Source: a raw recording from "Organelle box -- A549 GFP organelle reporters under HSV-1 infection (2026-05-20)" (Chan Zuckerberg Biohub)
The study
Live A549 human lung adenocarcinoma cells, each well carrying one GFP-tagged organelle marker, were left uninfected or infected with mCherry-tagged herpes simplex virus 1 at MOI 3 and imaged on a spinning-disk confocal every 3 h. The collection lets organelles be compared with and without infection.

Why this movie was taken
It is one of several fields of the uninfected control well D4; infected fields with the same marker come from well C4. Top left: GFP-tagged EEA1, marking early endosomes, as a maximum projection that may not span the cells' whole depth. Top right: label-free phase, reconstructed from brightfield, one plane. Bottom left: the viral mCherry channel, one plane; no virus was added to this well. Bottom right: Hoechst (DNA), one plane. There are 8 frames, at 0 to 21 h after virus was added to the infected wells; 0.349 µm per pixel. Cells can move, divide or detach unseen between frames. Contrast is fixed, with gamma 0.7 for fluorescence, and the brightest parts can saturate. Bleaching, drift and focus are uncorrected. Fields of one well may overlap and are not independent replicates. The field was not chosen for what it shows.

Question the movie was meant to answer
Without infection, how do the early endosome marker, the nuclei and the cell layer look over 21 h, and what, if anything, changes?

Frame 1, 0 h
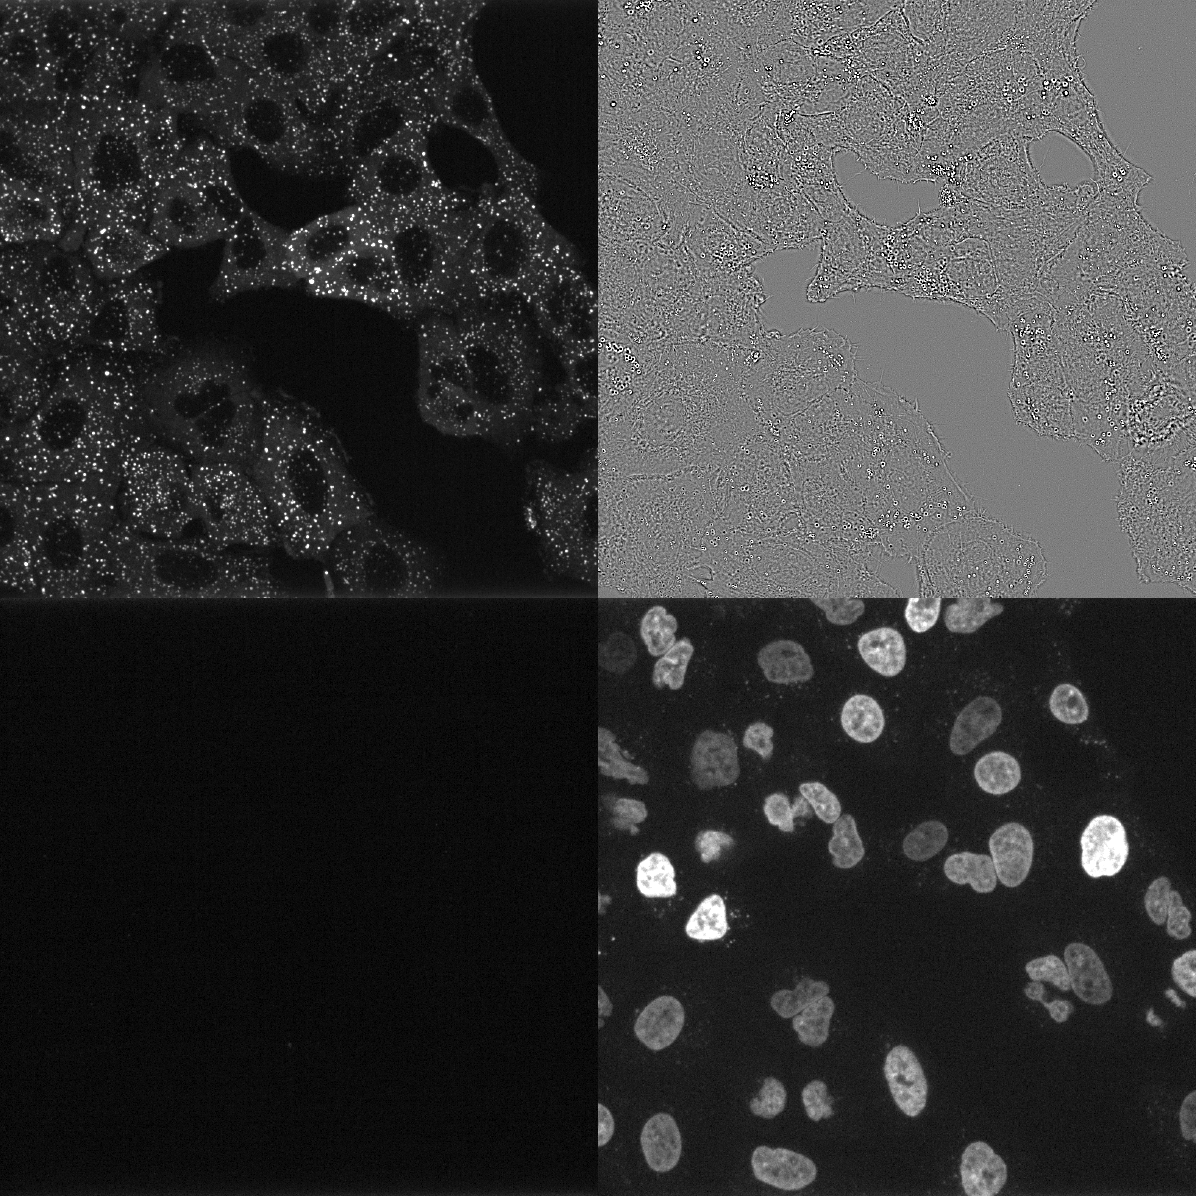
These A549 cells are lung epithelial tumour cells growing as a flat, still incomplete sheet, and they constantly internalise membrane and receptors. Newly formed vesicles fuse into early endosomes, where cargo is sorted for recycling or degradation. EEA1 is known to bind Rab5 and the lipid PI3P on these membranes and to tether them for fusion, so its puncta report endosomes carrying the protein, while the diffuse haze is probably its unbound cytosolic pool. This uninfected well will show how much endosomes, nuclei and sheet change on their own, as the baseline for HSV-1 infection.

At the start, EEA1 sits on many separate puncta scattered through the cytoplasm and is excluded from the nuclei. Puncta number and brightness differ between neighbours, with an especially bright group in the cells bridging the gaps. The sheet encloses two small holes and borders larger cell-free areas, leaving room to spread. It is already dividing: across the large gap, near the field border, two small condensed DNA masses face each other in a late anaphase or telophase figure, and the EEA1 puncta around them are dimmer than in the neighbours. Most other nuclei are smooth ovals in interphase, but several are lobed or fragmented, including a cluster of small connected pieces probably left by earlier faulty division. Hoechst brightness varies widely, which could reflect DNA content, chromatin compaction, dye uptake or focal position. The viral mCherry channel is essentially empty, as expected without virus.

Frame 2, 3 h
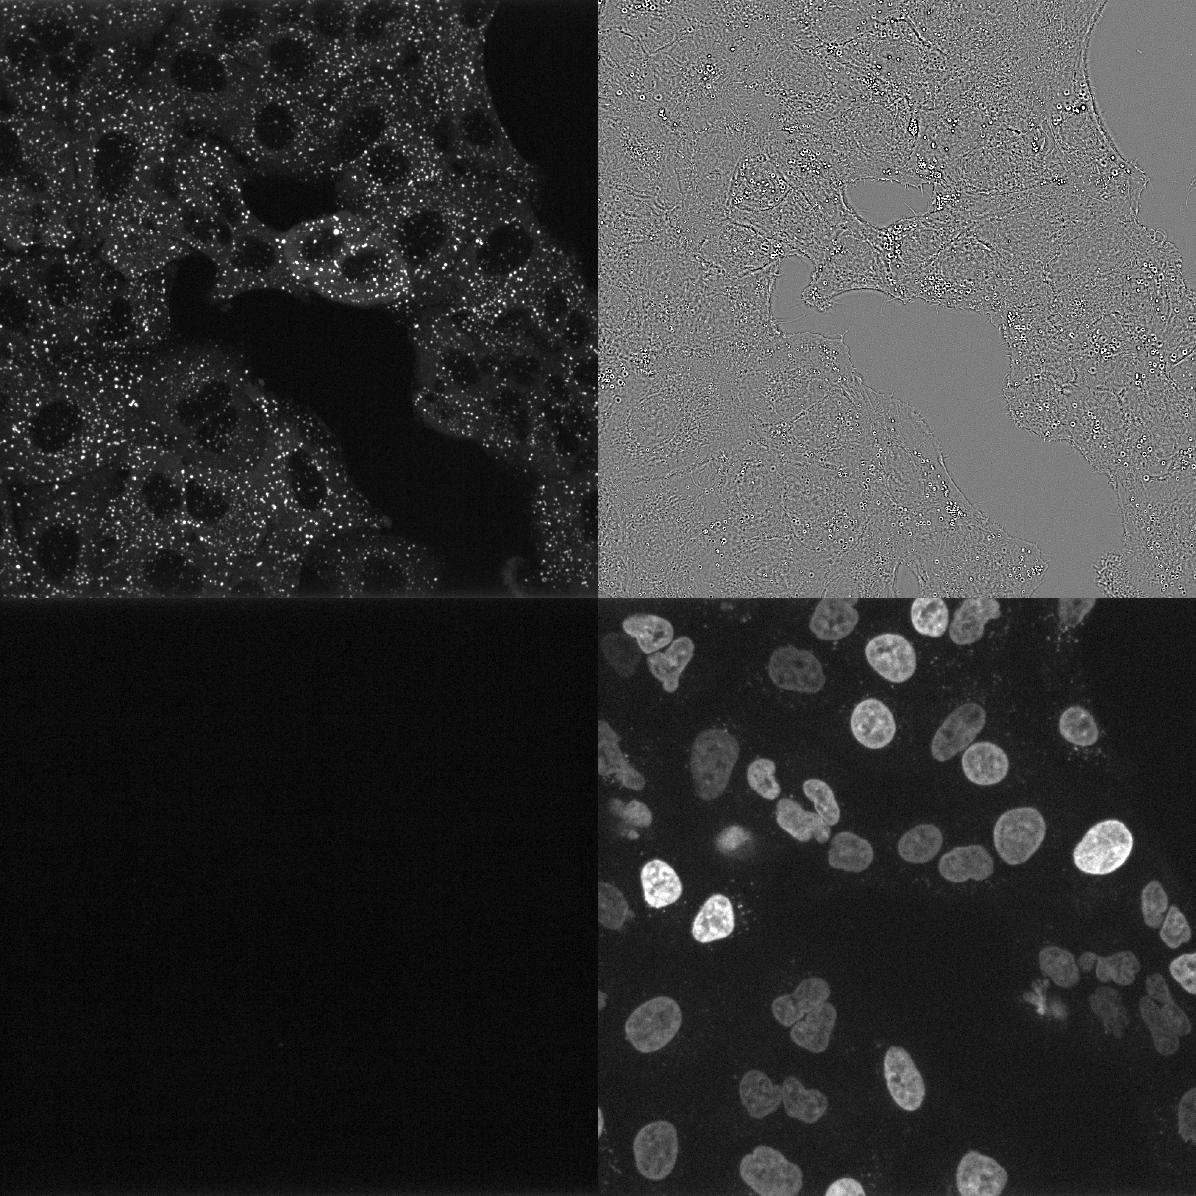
The sheet is spreading to close its gaps: the smaller enclosed hole has disappeared and the larger one has shrunk by about a third, with cytoplasm carrying EEA1 puncta now occupying the reclaimed space. Neighbouring cells probably extended actin-driven protrusions, perhaps aided by contraction around the holes, although 3 h sampling hides the mechanism. The large open gap narrows only modestly, by about a tenth.

Divisions already under way at the start are finishing. The condensed anaphase or telophase pair across the gap is gone, and larger, dim nuclei, one of them crumpled, now lie there, probably its decondensing daughters. Two small, crumpled neighbouring nuclei in the lower part of the sheet have become larger, while their densely punctate cells have flattened. This fits daughters re-spreading after a division before the movie. They are also dimmer, but undivided nuclei lose a sixth or so of their Hoechst signal as well, so decondensation is not the only cause. Beside the large gap, the fragmented nuclear group has rearranged and includes a ragged, blurred, bright DNA body; mitosis, dying DNA or a focal change could explain it.

EEA1 remains punctate and cytoplasmic, so the early endosome pattern persists through this remodelling. One bridging area with two nuclei now stands out, with higher haze and bright puncta near the nuclei. The viral channel stays empty.

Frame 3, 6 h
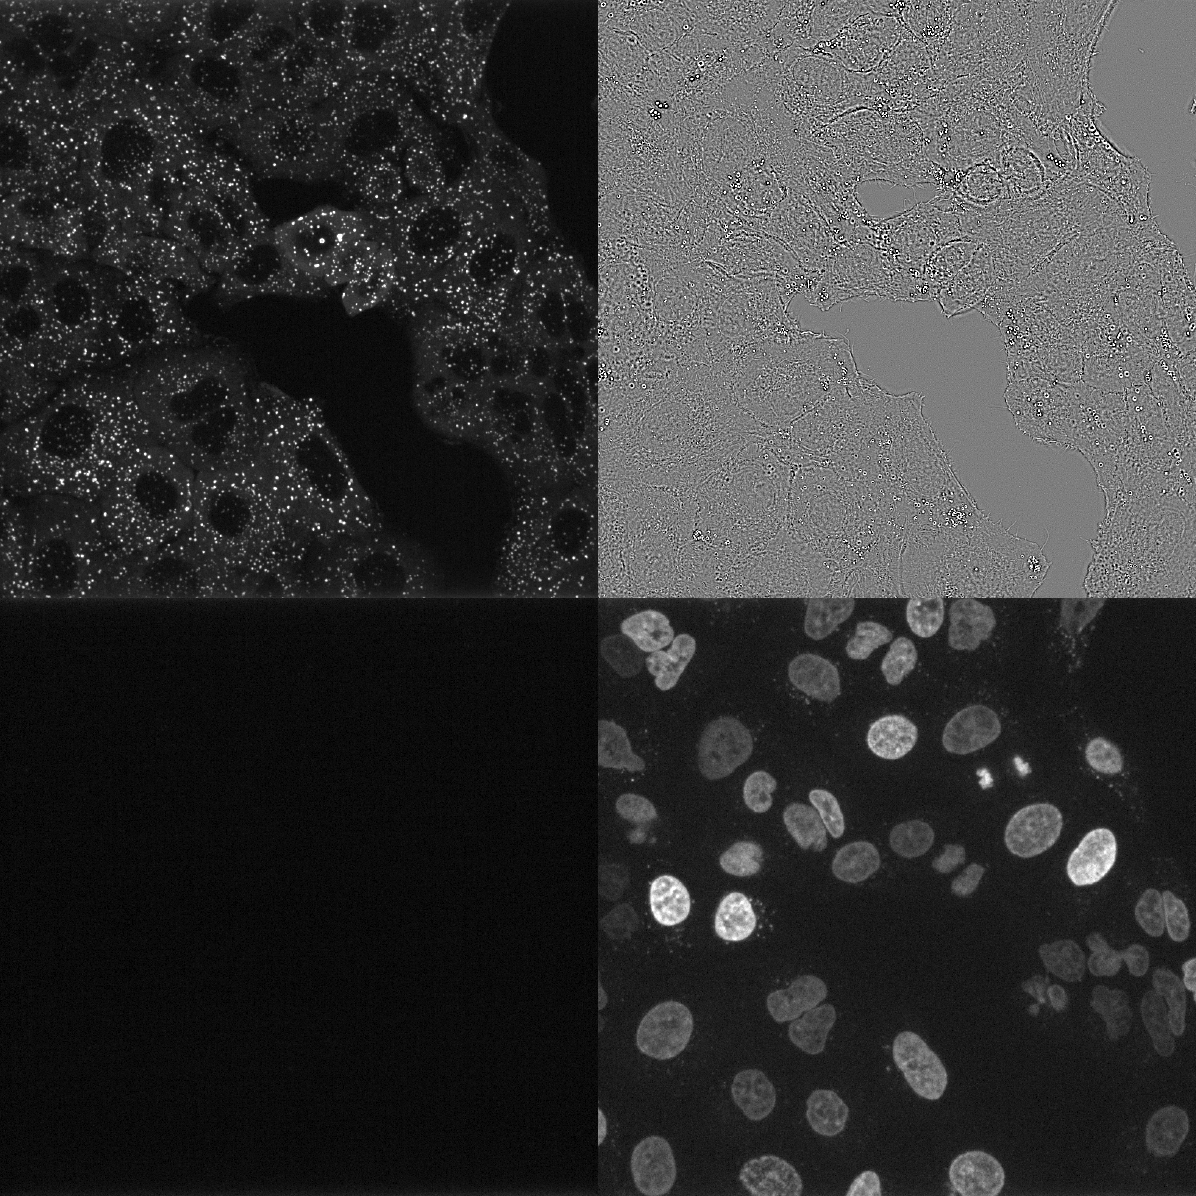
The sheet is proliferating as it spreads. Above the bridging cells, a round interphase nucleus has been replaced by two compact, bright DNA masses in paired, rounded cells, a late anaphase or telophase figure in which one cell is becoming two. Two other nuclei, one near the top and one in the bright EEA1 bridge, have each given way to a pair of small, crumpled nuclei, most likely daughters whose envelopes have re-formed and whose chromatin is decondensing.

The ragged DNA beside the large gap is now several small, dimmer, smoother bodies. This favours a faulty mitosis that left micronuclei, though dying DNA remains possible.

Cells have filled the narrow inlet of the large gap and advanced along its lower part, while the enclosed hole shrinks slightly. EEA1 stays punctate across the sheet; one bridging cell has a large bright spot overlapping its nucleus, perhaps enlarged or clustered endosomes above or below it in the projection. The viral channel remains empty.

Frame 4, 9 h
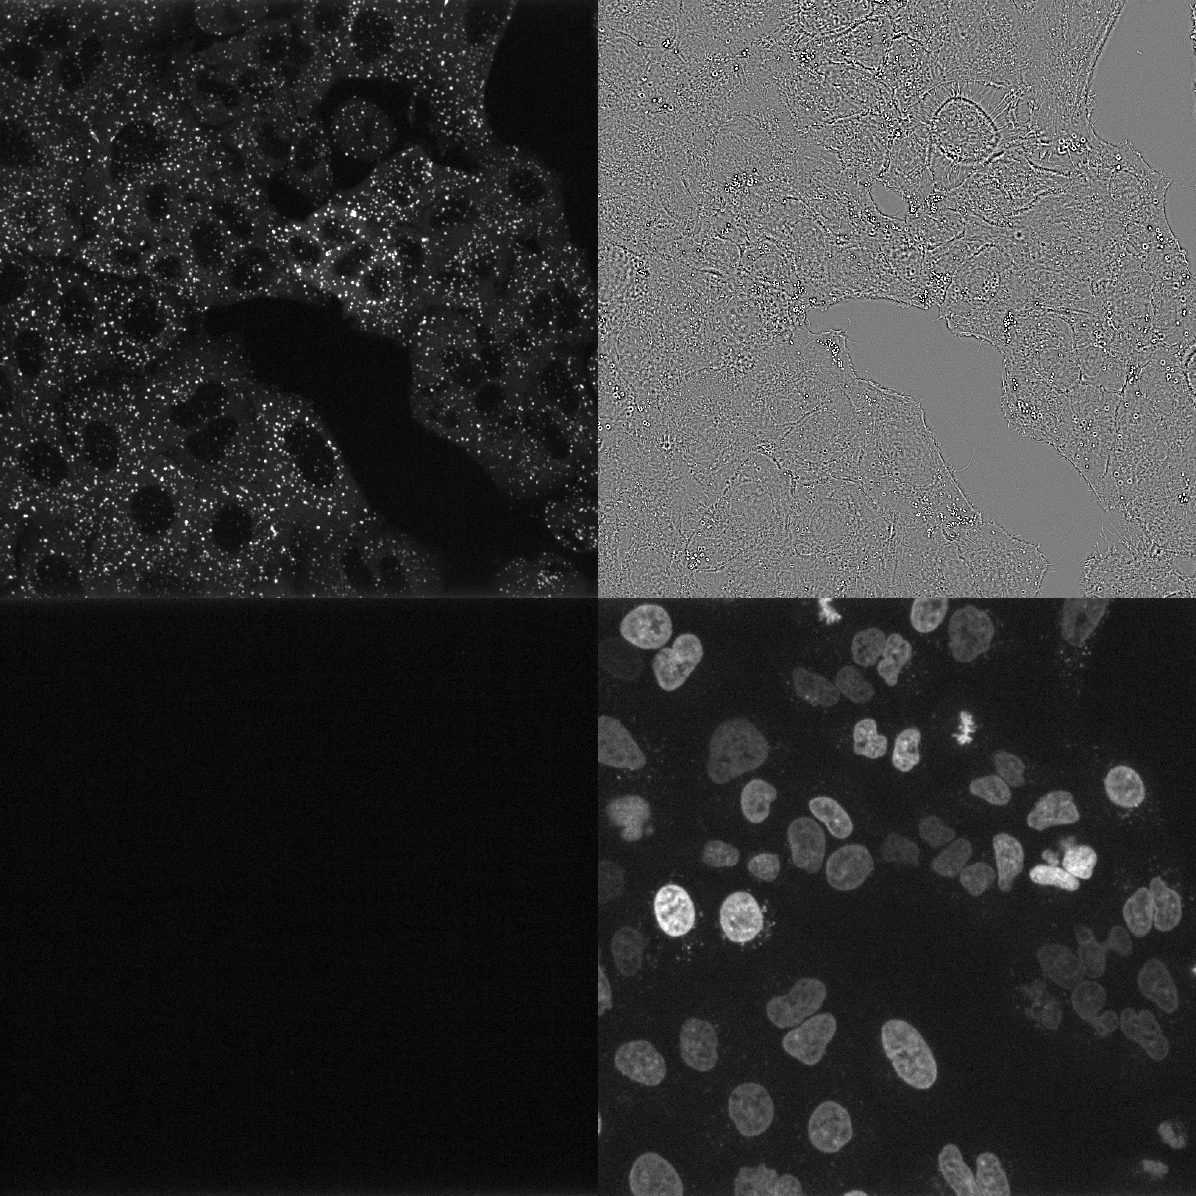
Cell division now dominates, with many nuclei splitting within the same few hours. One large interphase nucleus near the enclosed hole has become a metaphase plate seen edge-on. Its cell has rounded up, still tethered by fine radial strands, probably retraction fibres. The EEA1-poor ring around it is partly spanned by these strands or thin cytoplasm, so it is not simply a new gap. Another condensed figure lies at the top edge.

At least six former single nuclei are now pairs, and the earlier anaphase pair has decondensed into dimmer daughter nuclei. The bright nucleus on the right became two bright masses with blurred fragments beside them, suggesting missegregated chromosomes, although overlap or focus could contribute.

EEA1 puncta persist in the metaphase cell, at a density close to its neighbours', and around new daughters, so early endosomes are apparently inherited as separate vesicles. The large spot over a bridging nucleus is gone, and that nucleus has apparently become two, so division may have dispersed it. The enclosed hole has shrunk, but the large gap has made no net progress: its upper part narrowed, while its lower end widened where a cell drew in around two small, newly separated nuclei. Rounding for division therefore briefly reopens space that spreading had gained. The viral channel remains empty.

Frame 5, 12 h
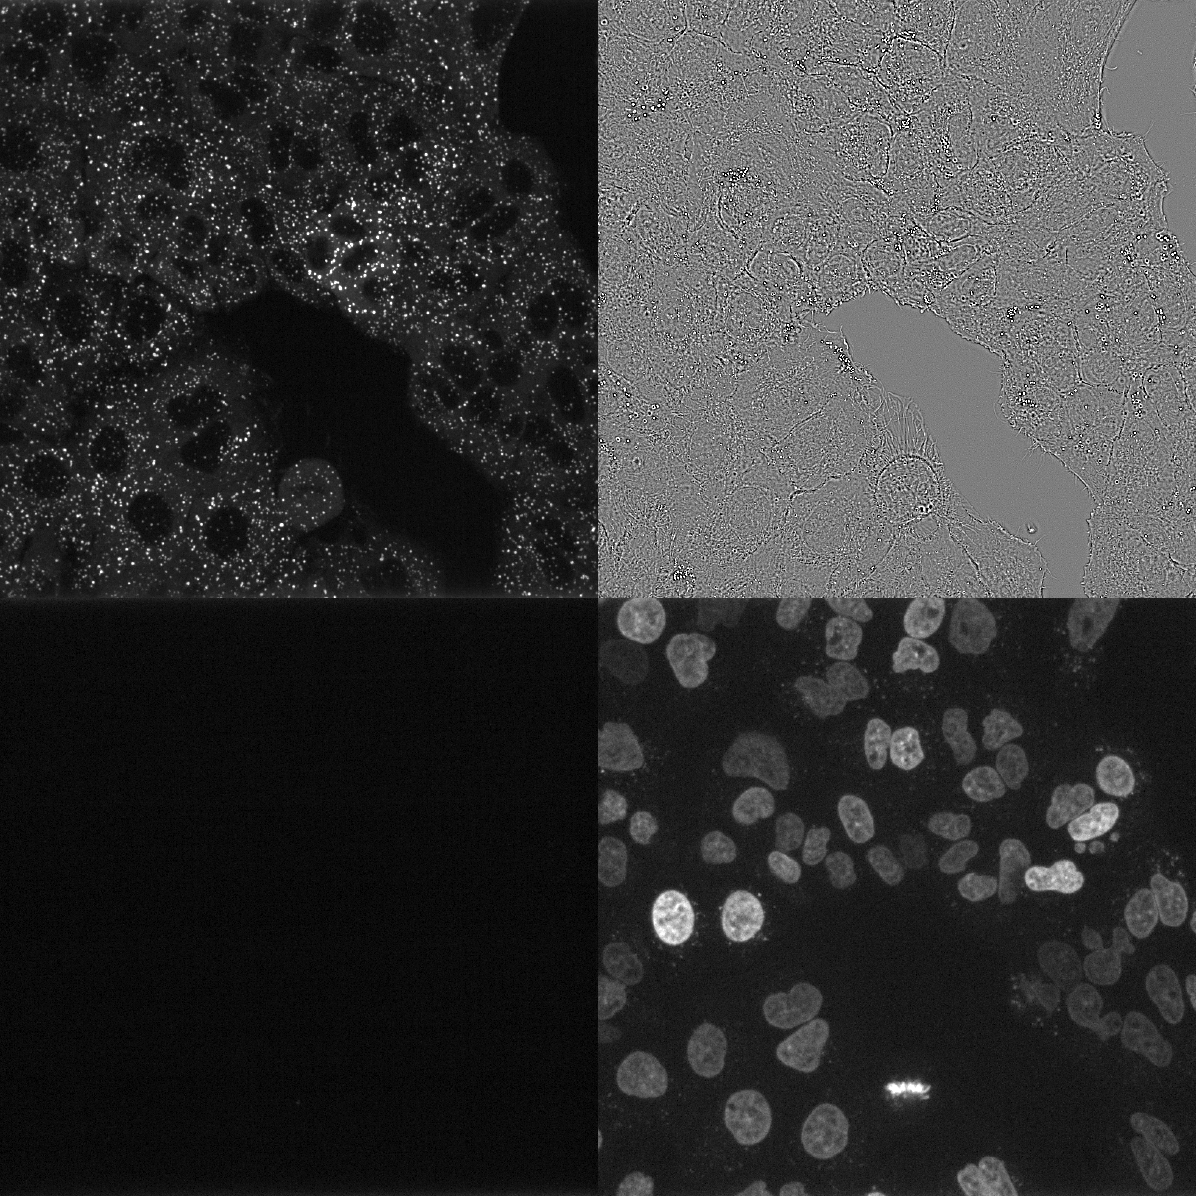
Divisions from the last frame are finishing as new ones begin, and re-spreading helps seal the sheet. The metaphase cell beside the enclosed hole has become two daughters with crumpled, decondensing nuclei. Its cytoplasm has flattened, and the hole is closed. Left of the bridge, two interphase nuclei have apparently been replaced by four small ones.

On the right, the two bright masses have separated into interphase nuclei. Several small round DNA bodies lie between them, probably micronuclei, which strengthens the case for missegregation.

The large interphase nucleus beside the open gap is now a metaphase plate. Its cell has rounded, leaving retraction fibres toward the free edge. There the EEA1 haze has risen, darker where the chromosomes exclude it, while separate puncta remain about as dense as in the neighbours but only about half as bright as in the same cell when flat. Thickening, endosomes outside the projected depth or partial EEA1 release from membranes could explain this; wholesale loss of EEA1 from endosomes does not fit.

Elsewhere EEA1 remains punctate, with the bright bridge cluster persisting. The large gap narrows at its lower end, where probable daughters have re-spread, but its border recedes beside the rounded metaphase cell, so overall it is no smaller. The viral channel stays empty.

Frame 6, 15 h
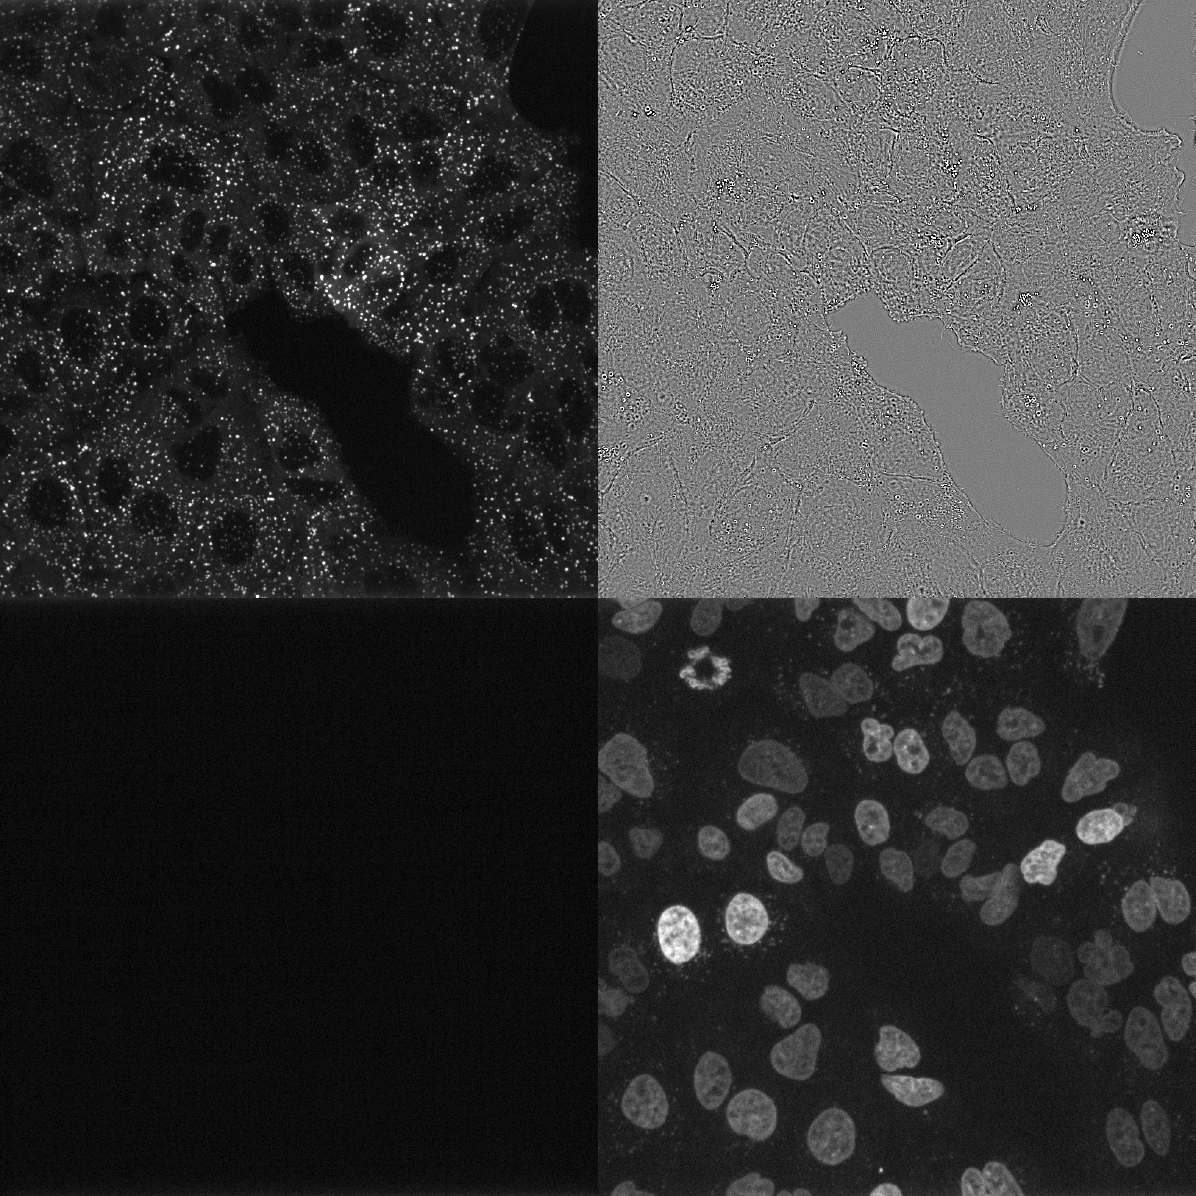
The sheet is closing its large gap partly through division and re-spreading. The metaphase cell at the free edge has become two daughters with small, angular interphase nuclei, and its rounded body and retraction fibres are gone. Their flattened cytoplasm now forms a stretch of the border. Cells have also joined across the gap's lower end, so the opening to the field edge is now an enclosed hole, roughly a third smaller than before. The separate clear area at the upper right, which had hardly changed for the first 9 h, has also lost about 40% of its visible area.

Around both daughter nuclei the EEA1 haze is back to about the neighbours' level and puncta stand out again. The raised mitotic haze was therefore reversible, which fits either cell rounding or temporary EEA1 release from membranes.

A lobed nucleus near the top left has condensed into a chromosome ring, probably prometaphase or metaphase seen end-on, and the EEA1 puncta around it are clearly dimmer than in its neighbours. Left of the gap, another lobed nucleus is now two, through an unseen division or separation of its lobes.

On the right, one round nucleus and the separate small DNA bodies can no longer be picked out; a blurred body abuts a bright nucleus. Movement, focus or death could explain this. The bridge's EEA1 cluster persists, rearranged, and the viral channel stays empty.

